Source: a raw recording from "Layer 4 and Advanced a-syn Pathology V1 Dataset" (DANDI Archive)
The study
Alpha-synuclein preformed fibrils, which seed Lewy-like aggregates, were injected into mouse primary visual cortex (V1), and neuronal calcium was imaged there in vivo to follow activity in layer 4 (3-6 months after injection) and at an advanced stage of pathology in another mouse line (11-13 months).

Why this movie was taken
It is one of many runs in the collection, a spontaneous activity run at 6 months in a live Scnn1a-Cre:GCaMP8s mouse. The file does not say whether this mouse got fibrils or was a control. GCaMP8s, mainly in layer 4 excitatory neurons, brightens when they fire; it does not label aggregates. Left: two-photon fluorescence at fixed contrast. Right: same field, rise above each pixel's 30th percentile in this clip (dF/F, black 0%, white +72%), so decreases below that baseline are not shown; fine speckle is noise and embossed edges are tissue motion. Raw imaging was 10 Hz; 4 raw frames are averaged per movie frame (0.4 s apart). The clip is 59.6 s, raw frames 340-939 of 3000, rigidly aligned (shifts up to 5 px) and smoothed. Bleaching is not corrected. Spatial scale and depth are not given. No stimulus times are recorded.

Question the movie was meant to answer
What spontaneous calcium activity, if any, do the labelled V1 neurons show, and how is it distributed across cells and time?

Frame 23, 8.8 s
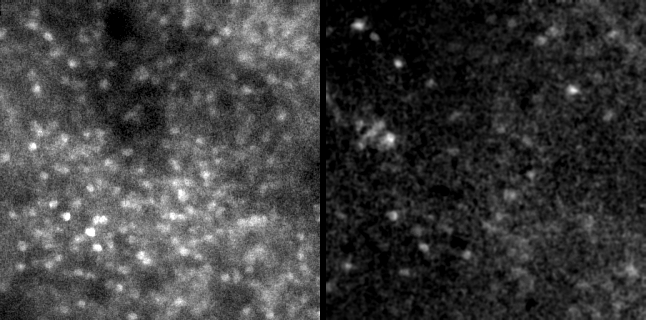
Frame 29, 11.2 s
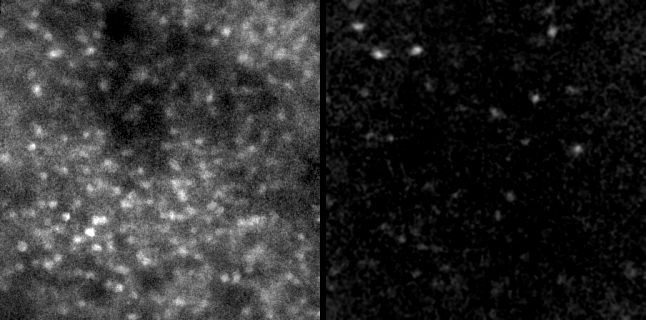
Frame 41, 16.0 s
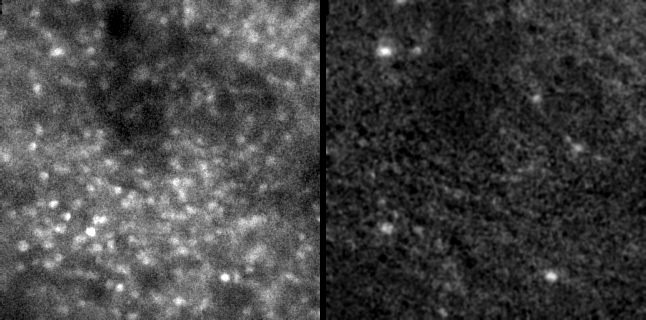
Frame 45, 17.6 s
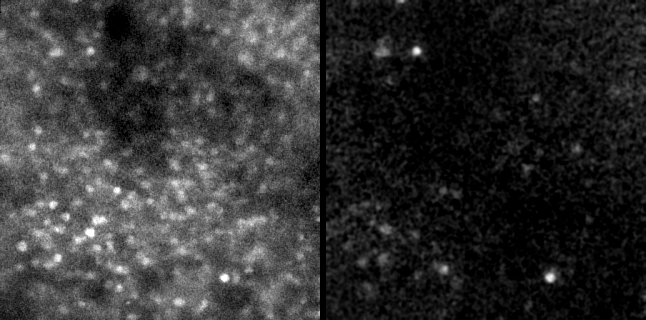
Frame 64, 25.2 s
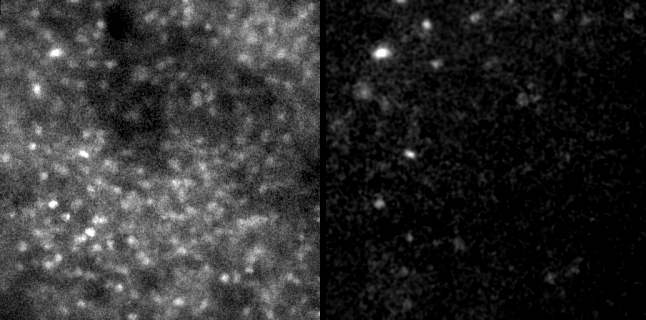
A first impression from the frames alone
Multi-second single-neuron bouts that overlap and hand over through the clip. Seen: single somata stay raised for many seconds. They include an upper-left neuron from about 4 to 12 s, a centre-right neuron from 10.0 to about 17.6 s, and a lower-right neuron from about 13.6 to 22 s. A second upper-left neuron is raised from about 9 to 37 s, the neuron below the shadow from about 44 to 54 s, and the shadow-edge neuron from about 47 s to the end. At most moments one or a few long-bout cells carry much of the visible soma signal, even when neuropil is near baseline. Known: GCaMP8s decays in well under a second, so old calcium cannot explain this. Inference: repeated spiking held up by persistent input, intrinsic excitability or slow calcium handling. This goes beyond the two bouts in the summary and suggests that long bouts are a common mode of activity here. Treatment is unknown, so no link to alpha-synuclein follows.

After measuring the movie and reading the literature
Single neurons stay bright for many seconds
In this clip 14 of 132 detected mouse visual-cortex cells stayed above half their peak brightness for at least 8 seconds, as did some cells in all five other recordings, but the cells did not visibly take turns or carry most of the signal, one listed cell is really two, and the cause is untested.

Untested first: no spikes, behaviour or 10 Hz data were available, so the cause of these bouts, and whether their tails are firing or calcium clearance, is inference.

What is seen is solid. All six named sites brighten for seconds, 12-24 times above noise. Of 132 detected cells, 14 stay above half peak for at least 8 s and 72 for at least 4 s. They are still somata; motion is at most 0.5 px. None of 150 cell-free positions exceeded 7x noise, and injected brief events measured 1.2 s.

The list needs correcting. The longest item, the upper-left 'neuron' at 9-37 s, is two touching cells. Clipping flattens three plateaus, and the lower-right bout shrinks from 8.0 to 4.4 s at its unclipped rim.

Two wider claims fail. Three top cells hold only 23-31% of positive soma signal, with about 30 cells above threshold at once. Coverage by the six sites matches random shifts, so there is no hand-over. Cells instead co-activate more than chance, also after the first 10 s.

Bouts of at least 8 s occur in 50 of 618 cells across five other movies, 5 of 5, from four mice including a gratings run. Treatment is unknown, so nothing follows about fibrils.

Clustered firing explains this best. At three sites bouts last 7.6-10 s, whereas one event with the measured fall would stay above half for 1.7-3.0 s. Scattering inferred events in time shortens bouts in 8 of 8 traces if decay is 1-2 s, but in only 6 of 8 at 4 s. Separate upward steps appear in just 4 of 8. Falls of 2.4-5.3 s are far slower than the indicator, so the claim that old calcium 'cannot' contribute is too strong. My event counts per bout proved sensitive to the noise estimate and are withdrawn.

Processing: averaging four frames adds at most 0.4 s blur and hides faster re-steps, and my three-frame smoothing still returned 1.2 s for brief events. Alignment and fixed contrast cannot create isolated bouts, though the contrast clips tops and the 30th-percentile baseline can shift widths. The clip is 600 of 3000 raw frames by an unknown selection rule, so counts are not rates, and bouts at its edges are truncated.

No source paper was found; the record is silent. The nearest opened paper reports firing fluctuations up to tens of seconds in isolated cortex. Only the layer 4 GCaMP8s setting is left as new, which makes this an ordinary finding.

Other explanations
1. Slow calcium clearance or buffering lengthening short bursts. For: slow falls; 4 of 8 traces without a second step group; at 4 s decay the shuffle no longer rejects chance in 2 of 8; only 3 of 32 long-bout cells show a separate fast event. Against: bouts at three sites outlast a single measured fall 2.8-fold or more; fast falls exist (10% of sharp-onset events halve within 0.8 s); a fast event occurs at the upper-left blob at 55.6 s. Sole cause about 12%; contributor to tails about 50%.
2. Chance overlap of independent brief bursts: rejected in 8 of 8 at 1-2 s decay, 6 of 8 at 4 s. A shuffle tests independence only; a bursty-process null was not run. About 5%.
3. Overlapping cells: shown at 1 of 6 sites; elsewhere the centroid is stable. Main cause elsewhere about 3%.
4. Axial drift, motion or neuropil: isolated still somata, local surround removed, |r| with field brightness <=0.38. Slow axial drift not directly testable. About 5%.
5. Display clipping: flattens 3 plateaus, hides steps and alters widths; does not create bouts.
6. Damaged or nuclear-filled cells: resting contrast does not predict bout length (rho 0.02); nuclear filling not resolvable. About 5%.
7. Alpha-synuclein effect: not testable, treatment unknown.

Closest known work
Nearest: PMC5766587 (passages opened): spontaneous firing fluctuating from milliseconds to tens of seconds. Same time scale; differs in being isolated S1 slices recorded electrically, in ensembles. What is left as new is only the setting: GCaMP8s layer 4 V1 cells in vivo, with counts. PMC8643497 (passages opened): awake imaging after fibril seeding, S1 layer 2/3; more spontaneous activity, unchanged transient decay; studies isolated transients, not bouts. PMC10060165 (opened): jGCaMP8 in mouse V1, median half-decay after gratings 84 ms for 8f and 8m, 8s significantly slower; the passages read give no V1 number for 8s. PMC5604087 (passages opened): brief synchronous GCaMP6 epileptiform events, 0 of 7 Scnn1a;Ai93 mice; unlike these bouts. PMC9512619 (passages opened): fidget-linked responses in visual cortex including Scnn1a cells; bout durations not compared.

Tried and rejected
Hand-over and dominance by a few cells; motion and focus; background false positives and filter broadening; greedy event counts per bout, withdrawn after the control; brighter resting cells having longer bouts; matching the field to runs 868 and 852 (best correlation 0.11). Not run: 10 Hz deconvolution, bursty-process null, known controls.

